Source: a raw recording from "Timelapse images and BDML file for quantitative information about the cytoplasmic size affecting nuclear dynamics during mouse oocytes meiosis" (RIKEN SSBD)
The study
The authors follow live mouse oocytes with normal, experimentally halved or doubled cytoplasm through meiosis I by 3D confocal time-lapse, to test whether and how cytoplasm size bears on the acentrosomal spindle and chromosome alignment.

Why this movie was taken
It is one of a set used to track misaligned chromosomes by their kinetochores. Whether this oocyte's cytoplasm was normal, halved or doubled is not recorded. Magenta: chromosomes (H2B-mCherry). Green: kinetochores (2mNeonGreen-CENP-C). The spindle is unlabelled and may be seen side-on, tilted or end-on. Single panel, 53 µm field (0.133 µm per pixel), smaller than the cell. 121 frames, 3 min apart as listed by the archive, 0 to 360 min from the first frame; time of nuclear envelope breakdown is not recorded, and it may cover only part of meiosis I. Frames 32-60 (about 93-177 min) are missing and shown black. Each frame is a maximum projection of 29 planes 1 µm apart, lightly smoothed, with fixed contrast per channel (gamma 0.8 on magenta), so depth is lost. Segments were joined and reversed to play forward (direction inferred from meiotic stages). Whole-field shifts may be microscope re-centring.

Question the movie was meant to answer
How do the chromosomes and their kinetochores change in arrangement and position over time, and does any chromosome lie apart from the others?

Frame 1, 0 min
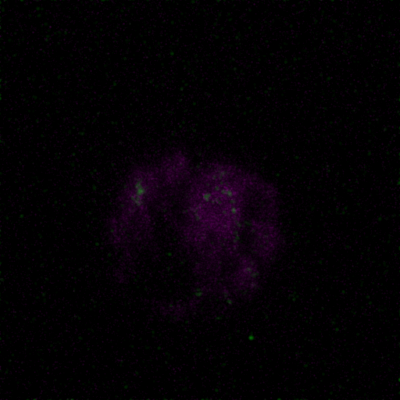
The mouse oocyte is probably still in prophase I arrest, or just leaving it, with its chromosomes confined to the large nucleus called the germinal vesicle. H2B-mCherry spreads as faint, cloudy chromatin through a rounded territory about 23 µm across, with no compact bivalents resolved. The chromatin-poor gaps may include the nucleolus, though neither it nor the nuclear envelope is labelled. CENP-C marks centromeres in several groups, one at the nuclear margin and others over the densest chromatin, consistent with centromeres gathering at shared heterochromatin. The weak signal and projection prevent a count, and a lone spot outside the chromatin cannot be called a chromosome.

Mouse oocytes are known to carry 20 bivalents, homologous pairs joined by crossovers. After envelope breakdown these condense, and microtubules from many acentriolar organizing centres build a spindle without centrosomes. Kinetochores then attach, often wrongly at first, and correction over hours brings bivalents to the equator before anaphase I separates homologues.

The experiment asks whether cytoplasmic volume affects this alignment, since a large cytoplasm might dilute spindle-assembly or checkpoint factors. This oocyte's volume class is unknown. Scattered centromeres here reflect nuclear organization, so misalignment cannot be judged until a spindle axis exists.

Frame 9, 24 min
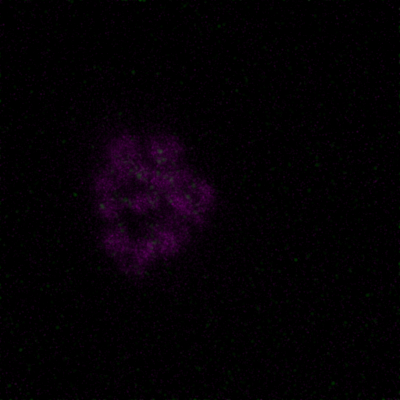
The oocyte is now leaving prophase arrest, which settles the earlier either/or: its chromatin draws together and begins to condense. The H2B-mCherry territory shrinks from about 23 µm to roughly 16 by 20 µm. The large chromatin-poor space narrows progressively between 3 and 15 min, and by 24 min the cloud has become knobbly clumps around smaller gaps. Rotation could alter the projected outline, but probably not produce the clumping as well.

Underneath, rising CDK1 activity probably drives condensation, nucleolar disassembly and envelope breakdown. With no envelope marker, the moment of breakdown cannot be fixed, though loss of the rounded nuclear outline fits it having happened or being close.

CENP-C spots, grouped at first, are spread through the clumps from about 12 min, suggesting that shared centromere clusters are separating as bivalents individualize. Their fainter signal need not mean CENP-C loss. No bivalent is resolved or clearly isolated, and no spindle axis is evident, so alignment still cannot be judged.

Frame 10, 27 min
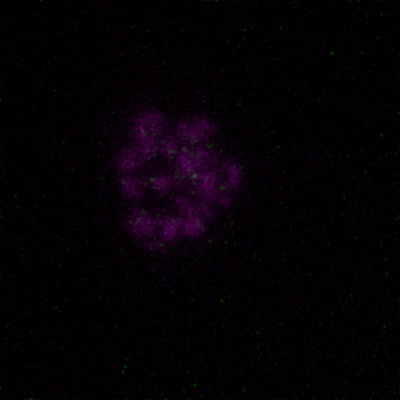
Condensation continues without further contraction: the chromatin territory stays about 16 by 19-20 µm, so the main change is within it. H2B-mCherry now forms somewhat more distinct lumps, with three along one edge and a partly separated lobe on the opposite flank, around the same two chromatin-poor gaps. Bivalents are probably shortening and pulling out of the shared mass as condensins compact them. In one 3 min step, though, slight rotation could also open gaps in projection.

The whole group also shifts by about 4-5 µm with its arrangement largely kept. That fits re-centring or bulk drift, not individual chromosomes being pulled by microtubules.

CENP-C spots remain dispersed over the chromatin and beside the gaps, with no paired rows or common axis that would suggest bivalents oriented on a spindle. The flank lobe still lies against its neighbours, so no chromosome is clearly apart, and envelope breakdown still cannot be timed.

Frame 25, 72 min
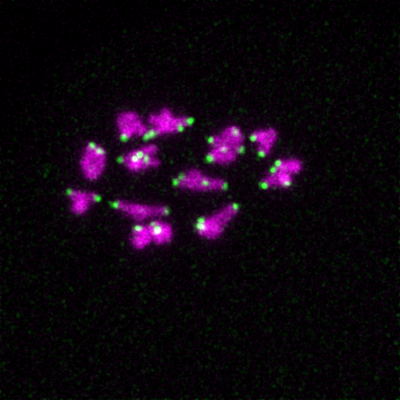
The oocyte is now in prometaphase I: its bivalents have individualized and are spreading apart. Separate bodies emerge by 36-42 min, while the group widens steadily along one axis, from about 19 µm at 27-30 min to 23 µm at 42 min and 31 µm at 72 min, staying near 18-19 µm across the other. That exceeds the original 23 µm territory, so the envelope has very probably broken down. Growing microtubules likely push the chromosomes outward as the unlabelled spindle elongates.

CENP-C sharpens into bright spots as H2B-mCherry brightens, fitting compaction, though reporter accumulation could add to it.

One bivalent stretches along the widening axis, its end kinetochores separating from about 5 µm at 48 min to 7 µm at 72 min. This suggests opposing pulls held by crossovers, although tilting could contribute. Others do not match: an oval one carries both visible CENP-C spots at one end, so attachment probably varies.

Only about a dozen masses are resolved, so some overlap or lie outside the stack. With no plate yet, none can be called misaligned.

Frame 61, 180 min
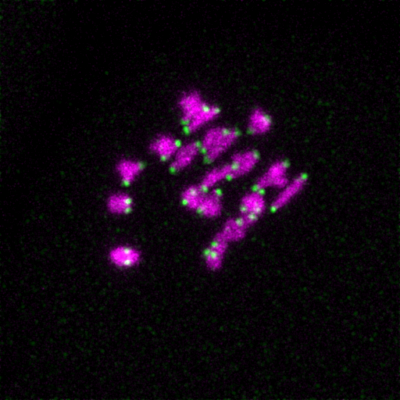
The bivalents are now biorienting on a shared axis, but no compact plate has formed. The group first stretches further, from about 31 µm at 72 min to 35 µm at 84-87 min, so the spindle probably kept elongating. By 90 min several central bivalents lie parallel with CENP-C at opposite ends, about 6 µm apart. Around them, many outer bivalents point their kinetochores inward and their arms outward, fitting a spindle that chromosomes surround and that probably pushes their arms out.

No images exist from 93 to 177 min, so individual bivalents cannot be followed across. By 180 min the shared kinetochore axis has turned by about 20-30°, probably by spindle or whole-cell rotation. Most bivalents have drawn closer along it, suggesting congression; the full span falls from about 34 to 28 µm, and the lone bivalent described next accounts for part of what remains. A slim bivalent still spans 6 µm, consistent with sustained opposing pulls.

One compact bivalent lies apart, about 7 µm from its nearest neighbour and 16 µm along the axis from the group's centre. Its two CENP-C spots sit only 1.5 µm apart, suggesting weak tension or an end-on view. It is the first good misalignment candidate, though others also remain off-centre.

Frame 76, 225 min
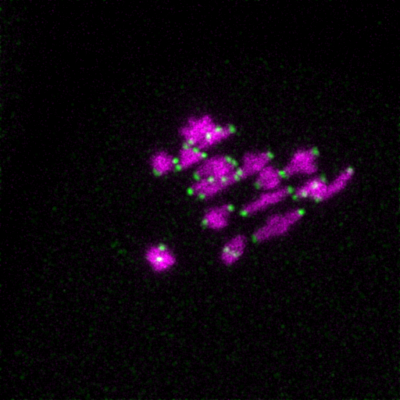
The oocyte is still in prometaphase I: the kinetochores of most bivalents are bioriented, but gathering at the equator stays incomplete. Two outer bivalents on the same flank as the lone one draw in against the main group between 186 and 204 min. Central bivalents remain stretched in parallel, their end CENP-C spots about 7 µm apart, fitting sustained opposing pulls. Their shared axis turns by roughly 20°, probably as spindle or oocyte rotates. Without the lone bivalent, centres still span about 19 µm along it, so there is no plate.

The lone bivalent persists as misaligned, 15-19 µm from the others' centre and about 9-14 µm from any neighbour since 195 min, farthest near 204-213 min. It lies near the spindle's long axis, possibly by a pole. Its closely spaced kinetochores repeatedly change facing, suggesting weak or unstable attachment, though tilting could contribute.

A second bivalent leaves the group's edge: it lies against the end of a long bivalent at 180-186 min, separates from 189 min and is about 9 µm from its nearest neighbour by 192 min. It then closes to about 5 µm by 204-216 min, suggesting late congression. Its CENP-C spots also stay close together, so its attachment may be one-sided, although the early contact could be projected overlap.

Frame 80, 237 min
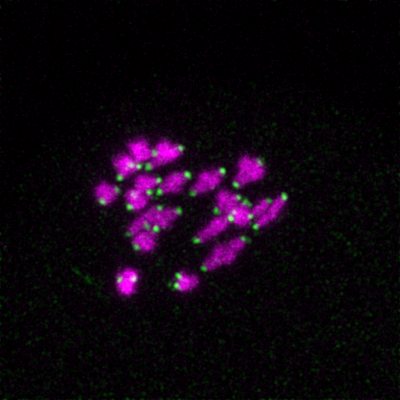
The oocyte remains in prometaphase I, with most bivalents under opposing pulls but still no tight plate. Central kinetochore pairs stay aligned, and the long outer bivalent holds its end CENP-C spots 6-7 µm apart. Without the lone bivalent, centres along the axis tighten only from about 19 to 17 µm. Overlapping bivalents separate into nearly the expected 20 bodies, probably because the spindle rolled or tilted as the group drifted.

The lone bivalent may be beginning to congress: its nearest-neighbour gap falls from about 9 to 6 µm, mostly after 231 min, and its distance from the others' centre from 15 to 13 µm. Tilt could shorten both. It stays compact, with kinetochores side by side about 2 µm apart, so biorientation is not evident.

The second outlying bivalent nears its neighbour by 234 min, then backs away, so the earlier suggestion of late congression weakens. By 237 min its visible CENP-C spots face outward together, suggesting both kinetochores are pulled toward one pole.

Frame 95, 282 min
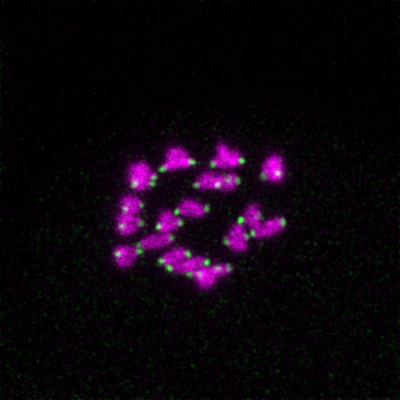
The oocyte is still in prometaphase I, and its lone bivalent has been drawn into the group and then out at the far flank. It reaches its nearest neighbours between 243 and 252 min, passes the long bivalents along one side of the group, and emerges from 267 min. By 282 min it is about 6 µm from its nearest neighbour and 13 µm from the others' centre, on the side opposite where it began. Overlaps at 255-264 min blur the track, but the body stays compact, with the strongest H2B-mCherry signal in nearly every frame, and moves no more than about 4 µm between frames. It is therefore very probably the same chromosome. Its two CENP-C spots remain only 2 µm apart, suggesting that unbalanced pulling carried it past the equator without stable biorientation, though spindle rotation could account for part of the path.

The second outlier meets the end of a long bivalent by 249-252 min and is not resolved apart again. That restores the idea of late congression, although projected overlap could exaggerate the contact.

The shared kinetochore axis turns by about 25°, and by 276 min the bivalents surround a nearly open centre. End kinetochore spacing in the longer ones falls from 6-7 to 4-5 µm. The spindle has probably tilted, showing its chromosome belt obliquely, though reduced tension could contribute. No plate or homologue separation is seen.

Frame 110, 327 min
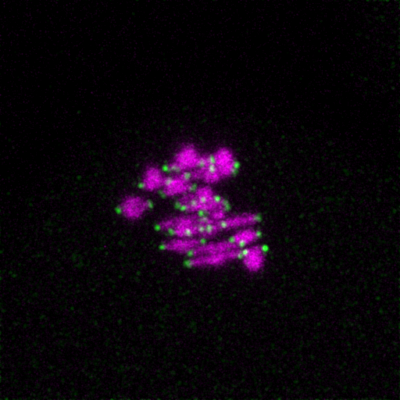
The oocyte is in late prometaphase I and approaching a metaphase arrangement: its bivalents close up into a ragged belt across the spindle's inferred axis. Their centres' spread along that axis falls from about 21 to 15 µm, with the clearest tightening after 312 min, and they fill the once-open middle. Kinetochore pairs line up, and end spacing in longer bivalents returns to 5.5-7 µm. The earlier shortening was therefore probably tilt more than lost tension. A ring turning side-on would also narrow in projection, so congression and rotation probably both contribute.

The far-flank outlier remains apart until 318 min, then reaches its neighbours by 327 min. Its kinetochores first spread from about 2 to 3 µm along the shared axis, suggesting that it biorients before congressing.

On the opposite flank, one bivalent now lags about 10 µm from the others' centre and 4.6 µm from its nearest neighbour. Its CENP-C spots face opposite ways, 4 µm apart, so it is probably bioriented but still off the equator. No homologues have separated.

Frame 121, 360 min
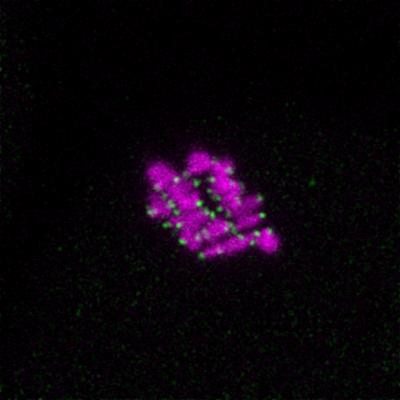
The oocyte ends the movie in late prometaphase I, with its bivalents in a bioriented but ragged belt and one still out of line. The lagging bivalent merges with the group by 333 min, so congression probably continued, helped in projection by rotation. By 339 min the belt is little wider than one long bivalent, then it opens into a ring by 348-354 min and narrows to a slit by 360 min. Such fast reversal fits the spindle tilting, with bivalents around its sides. The middle I described as filled at 327 min was therefore probably a ring seen side-on.

The former far-flank outlier stays within one end of the belt until overlaps hide it around 339 min, so its congression appears to hold. The bivalent now out of line is a different one, from the belt's other end. This compact body is already beside the long bivalents' ends at 327 min, then sits clearly beyond them from 342 to 360 min, about 9 µm from the group's centre. One CENP-C spot faces away from the belt and a second may lie about 2 µm from it, but neighbours' end kinetochores lie alongside, so poor biorientation is only a guess.

Long bivalents still span about 7 µm between end kinetochores. Homologues stay joined, so anaphase has not begun.

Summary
In a mouse oocyte entering meiosis I, condensing bivalents must be attached by their kinetochores to opposite poles of a spindle built without centrosomes, while crossovers hold the homologues together against the pull. At 0 min the chromatin was diffuse and CENP-C clustered, probably still within the germinal vesicle. By 24-27 min the chromatin had contracted into clumps and the CENP-C spots had dispersed. Individual bivalents emerged by 36-42 min and spread to about 31 µm by 72 min and 35 µm by 84-87 min, probably as the growing spindle pushed them outward. By 90 min several central bivalents lay parallel with kinetochores at opposite ends, so biorientation began well before alignment. After the gap (93-177 min), most bivalents had drawn together while a few stayed outside. One of these very probably crossed from one flank of the group to the other between 237 and 282 min before joining the belt by 327 min. Turning of the shared axis and an opening and closing centre from 276 min fit a tilting chromosome belt. At 360 min the belt was ragged and homologues were still joined. The unlabelled spindle is inferred throughout.

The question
The movie answers in large part. Kinetochores go from clusters (0 min), to dispersed spots (24-27 min), to opposite-end pairs on a shared axis (90 and 180-225 min), and the bivalents gather into an imperfect belt (327-360 min). One bivalent clearly lies apart from 180 to about 237 min, roughly 9-14 µm from any neighbour between 195 and 225 min, then reaches the group by 252 min. Very probably the same one, followed by its compact shape and strong H2B-mCherry signal despite overlaps at 255-264 min, stands about 6 µm beyond the opposite flank at 282 min and is back against its neighbours by 327 min. A second bivalent leaves the group's edge at 189 min and rejoins by about 252 min. A third, compact bivalent lies at the belt's edge at 360 min; it is distinct from the far-flank one, because both are visible at opposite ends of the belt at 327 min. Projection, the missing frames and the unrecorded cytoplasmic volume prevent 3D distances or any conclusion about size.

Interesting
1. The outlying bivalents were often compact, with CENP-C spots only 1.5-2 µm apart (180-237 and 282 min), whereas many central ones spanned 6-7 µm. The first outlier also kept this close spacing after passing to the far flank, and its spots widened to nearly 3 µm before it joined the belt. Both kinetochores may have faced one pole, or lacked stable attachment, until then. Confidence is moderate, since an end-on view looks similar. Kinetochore tracking in the original stacks, with cold-stable microtubule staining, would test this.

2. Bivalents surround a chromosome-poor centre as late as 348-354 min, narrowing to a slit by 360 min. They may line the surface of a spindle that excludes chromosomes from its core, as in the prometaphase belt of other mouse oocytes, where chromosomes congress along the spindle surface to the rim of the future equator [PMC12457643]. Confidence in the ring is fairly high, but low in its cause. Labelled microtubules and 3D reconstruction would test it.

3. Some bivalents are slim and long while others are oval or angular (225 and 282 min). Crossover number and position, or chromosome size, could set how far each stretches. Position could matter too: in other mouse oocytes, bivalents moving to the inner equator stretch earlier than those left outside [PMC12457643]. This is a guess, because tilt and differing tension also contribute. Chromosome-specific probes and chiasma mapping, compared with 3D stretch and position, would test it.

